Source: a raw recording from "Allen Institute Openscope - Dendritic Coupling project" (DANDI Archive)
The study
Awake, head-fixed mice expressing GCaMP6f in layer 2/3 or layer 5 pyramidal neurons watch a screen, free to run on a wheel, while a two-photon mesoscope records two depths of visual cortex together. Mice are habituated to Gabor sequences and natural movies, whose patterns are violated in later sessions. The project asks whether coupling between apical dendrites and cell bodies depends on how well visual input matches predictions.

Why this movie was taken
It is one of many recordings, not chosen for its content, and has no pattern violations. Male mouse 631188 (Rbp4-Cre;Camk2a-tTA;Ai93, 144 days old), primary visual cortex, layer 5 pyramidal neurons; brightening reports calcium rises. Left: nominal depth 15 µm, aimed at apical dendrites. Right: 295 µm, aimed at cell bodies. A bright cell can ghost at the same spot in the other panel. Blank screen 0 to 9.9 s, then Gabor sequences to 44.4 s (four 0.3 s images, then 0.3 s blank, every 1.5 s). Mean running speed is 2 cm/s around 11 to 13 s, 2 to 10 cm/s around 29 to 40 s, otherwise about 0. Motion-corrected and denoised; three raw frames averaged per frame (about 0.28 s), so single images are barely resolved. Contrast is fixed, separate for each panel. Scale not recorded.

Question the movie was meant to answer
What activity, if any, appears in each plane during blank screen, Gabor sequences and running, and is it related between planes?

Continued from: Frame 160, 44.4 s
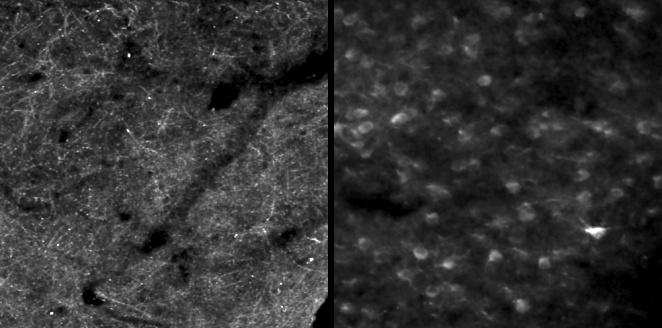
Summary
Layer 5 pyramidal neurons integrate local and feedforward input near the soma and, in other work, feedback at the apical tuft. Back-propagating and dendritic spikes can link the two. Here the population worked through sparse bursts lasting about a second, drawn repeatedly from the same small pool of cells. During the blank, single somata flashed at 5.6 and 7.0 s. Within half a second of image onset one soma peaked (10.3 s) and neuropil rose in both planes, before running was recorded; a wider set with many apical branches followed at 11.4 s. With the mouse still, neuropil swelled late in most Gabor sequences and soma bursts tended to start then, between lulls. The second run brought broad apical recruitment at 30.2 to 30.4 s and quicker turnover, most intense around 34 s when running was fastest. Activity waned as running slowed and stayed low after it stopped, until a lower-right soma fired at 44.4 s. Fading between bursts fits calcium clearance.

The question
The movie answers in part. Activity in both planes is sparse during the blank and increases with the images. Neuropil rises by 10% or more at onset, and about 57% of soma bursts during the images begin in the last third of the 1.5 s cycle, where chance predicts a third. Three other Gabor recordings from this dataset also show neuropil swelling in the second half of the sequence, including one of this mouse standing almost still. Individual cells do not answer every sequence. Running accompanies further activity, but with two bouts and images present its effect cannot be isolated. The planes are related: a central soma and the same branches fire together four times (13.4, 17.3, 33.0, 34.9 s), a top soma and branch twice (7.0, 33.0 s), a right-hand soma and its segments at 30.2 and 36.3 s, and a soma below the vessel twice (32.1/33.8 s). Bursts at 17.6 and 37.1 s lack an identifiable partner. No branch is traced to its soma. Shared input remains possible, and leakage between planes may add to the shared neuropil signal.

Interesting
1. The lower-right soma burst with similar brightness at 18.7, 21.8, 34.6 and 44.4 s, but its candidate branches lit only the last two times, and incompletely at 44.4 s. In other V1 layer 5 neurons about 40% of somatic events fade before the tuft, while single-branch events are rare (PMC6974354). Spike rate or tuft input may decide whether a burst arrives. Confidence: moderate for the pairing, low for the mechanism. Test: fill this cell, trace it between planes, and record spikes while imaging faster.

2. Bursts bunch around the fourth image and the blank that follows. Responses may build across a familiar sequence, or cells may prefer its last image or offset. Confidence: moderate for the timing, low for the cause. Test: shuffle image order and vary the blank.

3. Many scattered branches light up around the time of each running onset (11.4, 30.2 s), then fade while running continues. A brief arousal or feedback signal may reach many tufts. Confidence: low, with two onsets timed only to about two seconds. Test: average many onsets in darkness, then block neuromodulators locally or silence feedback.

